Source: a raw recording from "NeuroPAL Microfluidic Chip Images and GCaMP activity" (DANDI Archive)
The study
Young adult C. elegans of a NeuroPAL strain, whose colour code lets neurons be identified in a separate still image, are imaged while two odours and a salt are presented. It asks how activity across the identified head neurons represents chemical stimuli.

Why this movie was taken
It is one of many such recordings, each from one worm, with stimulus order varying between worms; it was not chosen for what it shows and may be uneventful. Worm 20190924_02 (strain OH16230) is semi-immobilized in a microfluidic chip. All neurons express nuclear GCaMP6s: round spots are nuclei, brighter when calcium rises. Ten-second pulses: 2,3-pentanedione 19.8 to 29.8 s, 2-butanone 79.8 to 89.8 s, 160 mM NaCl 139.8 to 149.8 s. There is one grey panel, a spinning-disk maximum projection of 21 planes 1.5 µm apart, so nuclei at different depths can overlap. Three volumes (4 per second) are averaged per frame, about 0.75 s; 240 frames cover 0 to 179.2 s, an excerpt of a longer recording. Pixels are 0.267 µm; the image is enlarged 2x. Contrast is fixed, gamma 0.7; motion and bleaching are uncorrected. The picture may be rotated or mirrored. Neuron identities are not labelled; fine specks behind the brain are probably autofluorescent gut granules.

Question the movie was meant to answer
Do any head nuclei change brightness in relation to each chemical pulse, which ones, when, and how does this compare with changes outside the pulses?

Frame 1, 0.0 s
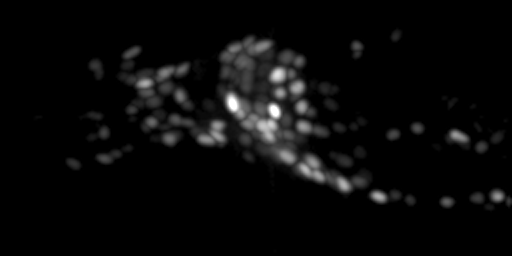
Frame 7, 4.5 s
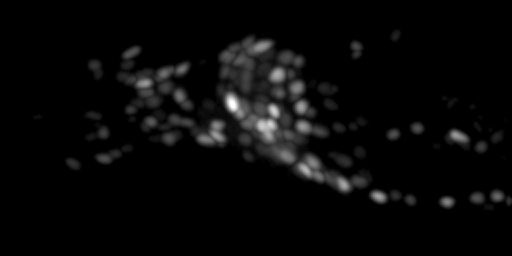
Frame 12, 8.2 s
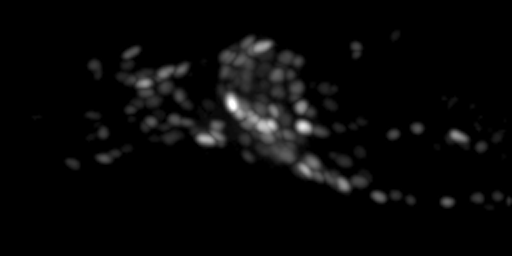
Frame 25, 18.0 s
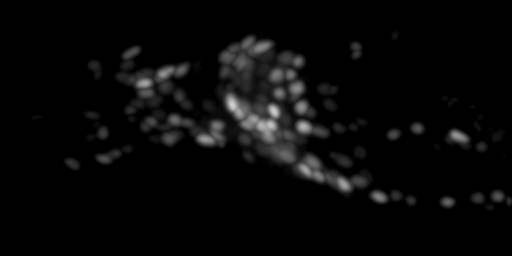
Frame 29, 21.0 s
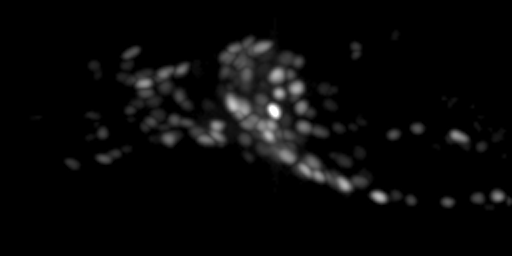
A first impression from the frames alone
All three exits from the reversal-like state occurred with the pair active, and the only long episode was the one in which the pair went quiet. Seen: the pair is bright at 0.0 s and the central nucleus drops by 4.5 s. The pair is still bright at 18.0 s, dimmer at 20.2-21.0 s, low from about 25 to 56 s, rising at 60.7 s and bright at 66 s. The central nucleus stays saturated through that quiet stretch and collapses by 68.2 s. At 122.2 s the flip occurs with the pair already bright, and that episode ends within 10 s. Inference: activity in the pair, or in something it reports, may help end the reversal-like state. If so, suppressing it, whether by odour or by the network, would lengthen the state. This would explain the 50 s versus <10 s durations that the notes leave open. It does not fit a simple AWC reading, because in other work AWC activation after odour removal tends to promote reversals, so the pair could instead be turn-related or forward-promoting. Only three exits were seen, the start of the first episode was not filmed, and the pair overlaps its neighbours in projection.

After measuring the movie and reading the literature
Brain state often ends with odour cells quiet
In this worm a pair of odour-suppressed cells was quiet through the one long reversal-like brain state and was active or recovering at all three endings, but across five worms 9 of 15 such endings came with the matched cell below its usual level, so the pair is not required for ending the state, although a weak effect cannot be excluded.

First, what is missing: the claim needs named neurons and manipulation of the pair. Neither can be done from projections, so cause is untested.

The worm's brain alternates between two opposed groups of nuclei, as forward-like and reversal-like command states do. The central nucleus belongs to the reversal-like group. The question was whether a lateral pair, quiet during the one long episode, helps end that state.

The pattern is in the pixels. At 3 of 3 exits the pair was active or recovering, and the single long episode, 51 s, was the one with a quiet pair. Only two episodes have both ends filmed, and at the long exit the left nucleus was still below its movie median.

Timing cuts both ways. The state began about 3 s before the odour with the pair active. The left nucleus then fell with pentanedione and later with butanone and salt, rebounding, as AWC does. The right nucleus sagged before the pulse, so it may carry network state. At the end, the pair left baseline at 53-57 s and the AVA-like nucleus at 57.8 s, judged on unsaturated pixels, so the pair led by 0.8-4.6 s. That favours the first reader, and corrects my first draft.

Other worms do not reproduce the rule: 0 of 4 scorable movies. In 9 of 15 exits across five worms the matched cell was below its median. In 6534 the longer episode had the cell active and the shorter had it quiet. In 6539 and 6548 several states ended with it at its floor. Over 13 complete episodes, duration was unrelated to the cell's level (rho -0.06; -0.16 to 0.04 across thresholds).

Against my reading: exit hazard was higher with the cell high (6/113 versus 9/235 frames, ratio 1.39), within the shifted null (p 0.2); four exits had a rising cell; power for a moderate effect was only about 40%. Without the two movies whose matching is weakest, low-cell exits are 3 of 7. So a required role looks wrong if the matching holds, while a weak role is not excluded.

Projection may mix neighbours into the pair and matched cells, and could lower or create state coding there. Averaging to 0.75 s blurs leads below about 1 s. The excerpt cut off the first episode's start, and contrast clipping hid the start of the AVA-like decline.

The likeliest account is an odour response falling inside a spontaneous long state (inference). The source papers could not be opened. The nearest opened paper, PMC13690342, already reports AWC OFF responses and AVA-group states unrelated to odour timing. What remains new is only a small, underpowered null comparison.

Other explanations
1. Pair activity, or something it reports, raises the chance of exit: about 15%. For: pair leads the decline in the one long exit; hazard ratio 1.39; 3 of 12 other-worm exits with a rising cell. Against: 9 of 15 exits below median; 6534 opposite in sign; no duration correlation. A required role is excluded if the matching is right; a weak or conditional role is not.
2. Network state feeds onto the pair, or the right ROI contains a state-coded neighbour: about 15%. For: right nucleus sags from 15.8 s, before odour. Against: left nucleus holds until the pulse; both nuclei rise about 11-15 s before anti-AVA cells do.
3. Pentanedione itself prolongs the state: about 5%. Against: in 6539 a 10.5 s episode with pentanedione ended 4 s after odour removal. Not excluded in this worm.
4. Motion, bleaching or saturation creates the pattern: rejected for the main events, since neighbours change in opposite directions; saturation delays the apparent raw AVA-like decline by about 2 s.

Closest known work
Nearest: PMC13690342 (opened, passages), NeuroPAL imaging with 1-octanol. Same: AWC falls on odour and rebounds on removal; AVA-group states are spontaneous with no obvious relation to odour timing. Differs: other odour; AVA averaged over recordings; it predicts AWC promotes reversals out of phase with odour, opposite in sign to the first reader's idea; no AWC-by-duration analysis seen. Left as new here: only a small null comparison of duration with AWC-like level, which is no discovery.
PMC8570696 (opened, passages): RIM transmitters lengthen reversals; no passage on AWC returned.
PMC8139836 (opened, passages): motor feedback via RIM reaches AIY and sustains forward runs.
PMC9232122 (opened, passages): attractive alcohols inhibit AWC; no state-duration result in the passages returned.

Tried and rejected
Needed but not possible here: 3D traces with NeuroPAL identities, and silencing or activating the pair. Run: state-threshold sweep, hazard with circular-shift null, power, onset order.
Rejected: a check episodes from linear detrending, spurious in the main movie (120-139 and 142-179 s); replaced by a running baseline. My first reading of 6537 as an 80 s reversal state, reversed after matching the bright anterior anti-AVA nucleus. My first-draft statement that the pair's rise did not precede the AVA-like decline; a check contradicts it. My first draft also omitted the 6548 exit at 97.5 s with the cell high and rising (0.77), which favours the claim. 6547 left out for polarity. 6539 and 6548 matches are the weakest, since state-coded neighbours overlap. Without them the exits with a low cell are 3 of 7 (main 68.2 s, 6534 64.5 s, 6537 154.5 s), so the argument leans on those two movies.

